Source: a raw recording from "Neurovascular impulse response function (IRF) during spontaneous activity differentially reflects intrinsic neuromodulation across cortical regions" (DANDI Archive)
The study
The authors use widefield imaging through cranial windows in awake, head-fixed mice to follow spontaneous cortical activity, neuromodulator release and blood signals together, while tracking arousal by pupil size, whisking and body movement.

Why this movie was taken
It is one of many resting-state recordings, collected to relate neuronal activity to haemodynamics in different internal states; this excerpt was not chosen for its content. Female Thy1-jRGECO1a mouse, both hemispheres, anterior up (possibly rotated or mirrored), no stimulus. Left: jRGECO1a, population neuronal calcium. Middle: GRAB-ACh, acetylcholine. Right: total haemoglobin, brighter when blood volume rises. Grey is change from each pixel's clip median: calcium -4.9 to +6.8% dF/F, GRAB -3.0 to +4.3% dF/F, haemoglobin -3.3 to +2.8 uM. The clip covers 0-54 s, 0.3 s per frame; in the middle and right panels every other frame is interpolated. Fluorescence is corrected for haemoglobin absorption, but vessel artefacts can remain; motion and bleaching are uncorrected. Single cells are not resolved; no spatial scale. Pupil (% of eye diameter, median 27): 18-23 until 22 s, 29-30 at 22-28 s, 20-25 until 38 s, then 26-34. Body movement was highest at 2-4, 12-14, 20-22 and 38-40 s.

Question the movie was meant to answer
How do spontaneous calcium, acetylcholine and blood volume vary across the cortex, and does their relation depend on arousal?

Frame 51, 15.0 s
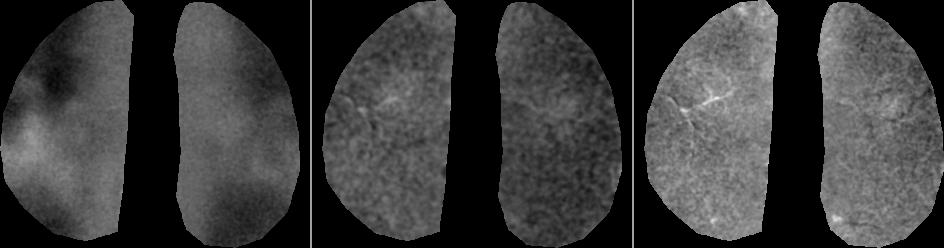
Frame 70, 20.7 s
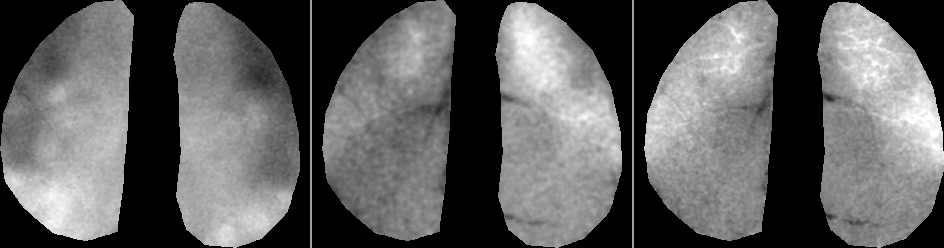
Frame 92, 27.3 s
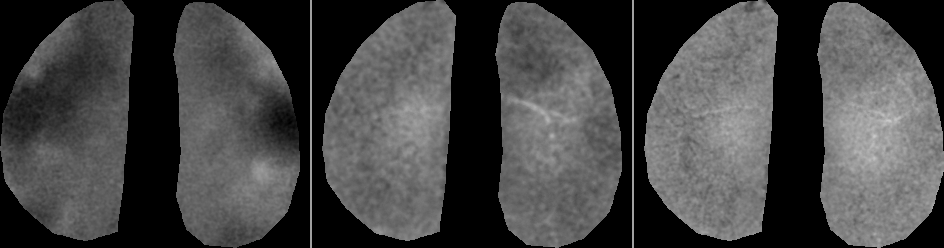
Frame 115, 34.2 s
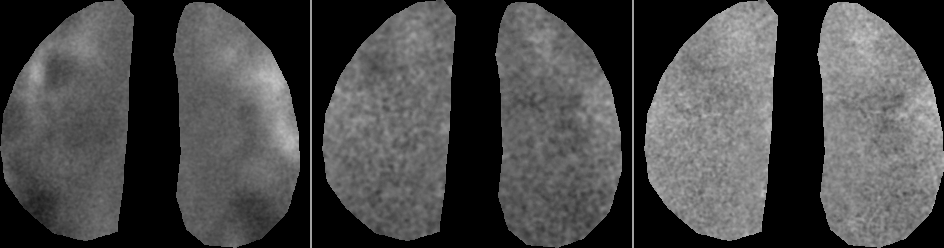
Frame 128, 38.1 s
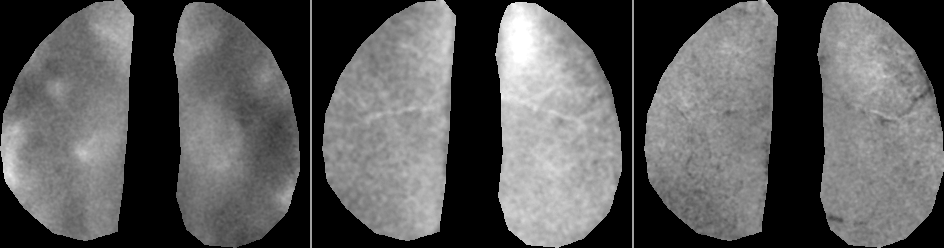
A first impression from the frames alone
The movement-like medial-posterior calcium pattern appears with almost no acetylcholine pulse. Seen: at 29.1 s calcium is raised medially and in posterolateral foci with quiet lateral cortex, the layout seen at 1.8-3.0, 20.7 and 49.2 s, yet GRAB-ACh stays near or below its median. From the notes: GRAB-ACh rises only briefly and weakly near 29.4 s. Inference: the shift of cortical activity can be separated from acetylcholine and may follow movement or thalamic drive. The bout comes just after the long 21-26 s cholinergic episode, so adapted or refractory basal forebrain output is another possibility. Caution: vessels darken in both GRAB and haemoglobin here, so correction error may hide part of a rise.

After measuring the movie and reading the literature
Brief movement-like brain pattern, small acetylcholine rise
During one movement bout a mouse's cortex showed the activity layout usually seen with movement in a single snapshot, followed by only a small rise in acetylcholine; longer-lasting layouts were followed by a clear rise in 16 of 17 cases, so one snapshot does not show that the two come apart.

The first reader saw the movement-type calcium layout at 29.1 s with acetylcholine near or below its median, and suggested the two can be separated. The test this needs, matched movement at fine time resolution with basal forebrain silenced or thalamus recorded, cannot be run here.

What is seen: the layout is present in one snapshot. Frame 98 matches at r 0.78; its neighbours do not. Acetylcholine in frame 98 is interpolated. The real samples rise from -0.64% to +0.26% within 0.6 s and then fall. That is small beside pulses of 2.5-2.8%, and typical of pattern-free moments (median 0.91). At the reader's comparison times 1.8 and 49.2 s acetylcholine was also near zero, because it peaks later. Allowing for haemoglobin uncovers no hidden pulse. Sampling therefore helped to make the apparent separation.

Some evidence favours the reader. This bin has the lowest acetylcholine of the clip's eight strongest movement bins, and stays 1.7 SD low after time spent in the layout is included.

The wider sample points to duration. Across five acetylcholine clips from four mice, acetylcholine stayed low after 23 of 42 one-sample appearances, 6 of 16 two-sample ones and 1 of 17 longer ones; shifting acetylcholine in time gives about 62% low. The difference held at four pattern thresholds. But duration and movement go together: in stronger movement the counts are 3 of 12 against 0 of 12, too few to separate them. Nine of twelve brief appearances with movement did have raised acetylcholine, so 29.1 s is in the minority. At stricter thresholds brief appearances carry some acetylcholine signal. The same mouse's other clip has a single long event, so it cannot test this.

My inference, at about 55%, is brief rather than sustained engagement. Chance resemblance of one snapshot and a true separation each remain possible at about 15%. Refractoriness is weakly disfavoured: a full pulse at 43.8 s follows another by 4.8 s, though the predicted sign appears, without significance, in four of five clips.

The nearest known result is PMC10238096: cholinergic axons increase on 43.5% of twitches and 75.8% of whisking bouts. GRAB-ACh rises after twitches and is more sustained in long whisking (PMC13251989), and cholinergic axons lag layer 2/3 neurons at locomotion onset (PMC11281783). The source paper was not found; its record does not mention this.

Verdict: the snapshot is real, the 97-101 span and the frame-98 acetylcholine reading are not, and the separation claim is not supported by one sample.

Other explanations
1. Chance or partial spatial resemblance of one snapshot (about 15%). For: frames at 31.5 and 35.1 s also exceed r 0.5 without GRAB; one-sample events match the shifted null at r > 0.5. Against: r 0.82, bilateral, during movement.
2. True separation of layout and acetylcholine, through movement or thalamic drive (about 15%). For: lowest GRAB of eight high-movement bins, -1.71 SD after dwell; 5 of 40 top-third movement bins show pattern with low GRAB. Against: GRAB rose 0.9%; sustained layout without GRAB was seen in 1 of 17 runs (5.7 s here, -0.02 z). Thalamus not recorded, basal forebrain not silenced: untestable here.
3. Adapted or refractory basal forebrain output (about 5%). Against: +2.39% at 43.8 s, 4.8 s after the 39.0 s pulse, whereas 29.1 s comes 7.5 s after 21.6 s. Residual against GRAB in the preceding 1-8 s: rho -0.31, -0.12, -0.28, -0.25, +0.31, all p > 0.14. Four of five are negative, the predicted sign, so this is weak and not excluded.
4. Haemoglobin correction error hiding a normal pulse (about 5%). Against: vessel-slope correction leaves +0.26%. A wrong global correction is not excluded.
Remaining about 5%: other. Sampling contributes to all: see tried_and_rejected.

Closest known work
Nearest: PMC10238096 (opened, passages). Cholinergic axons across dorsal cortex increase on 43.5% of whisker twitches (<0.5 s) against 75.8% of whisking bouts (>1 s). Same: brief movement often brings little cholinergic signal. Differs: axonal calcium, no cortical neuron map. Left as new: only the correlation between how long the calcium layout is held and GRAB-ACh, in five short clips.
PMC13251989 (opened, passages): GRAB-ACh rises after twitches and is more sustained in long whisking. It partly speaks against my reading, since short twitches did raise ACh on average. Differs: photometry, no map.
PMC11281783 (opened, passages): cholinergic axons in visual cortex lag locomotion onset by 477 ms and follow layer 2/3 neurons, so calcium can precede ACh. Differs: one area.
PMC11177117 (opened, passages): widefield jRGECO1a and GRAB-ACh3.0 method.
PMC13326863 (opened, passages): whisker twitches taken as markers of cholinergic input; auditory cortex.

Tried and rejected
Could sampling or excerpting produce it? Partly, yes. Frame 98 GRAB is interpolated, which made ACh look flat during the calcium snapshot. Calcium keeps every third 10 Hz frame, so a 0.1-0.5 s event is seen once and its length is uncertain; the pattern score has lag-1 autocorrelation of only 0.43-0.59. Clip-median subtraction sets what counts as 'near median', but not the 0.9% rise. One 54-s excerpt per recording; the bin was picked after the fact.
Replaced: hand-picked template (circular) by a held-out one; event-length window by a fixed one; Mann-Whitney test on non-independent events by within-clip time shifts.
Withdrawn: my earlier statement that one-sample events carry almost no ACh signal; it fails at thresholds 0.6 and 0.7 and during movement.
Needed and not possible: 10 Hz GRAB and calcium, movement at fine time, full 10-minute recordings, basal forebrain silencing, thalamic recording.
Searches for a closer match found none.

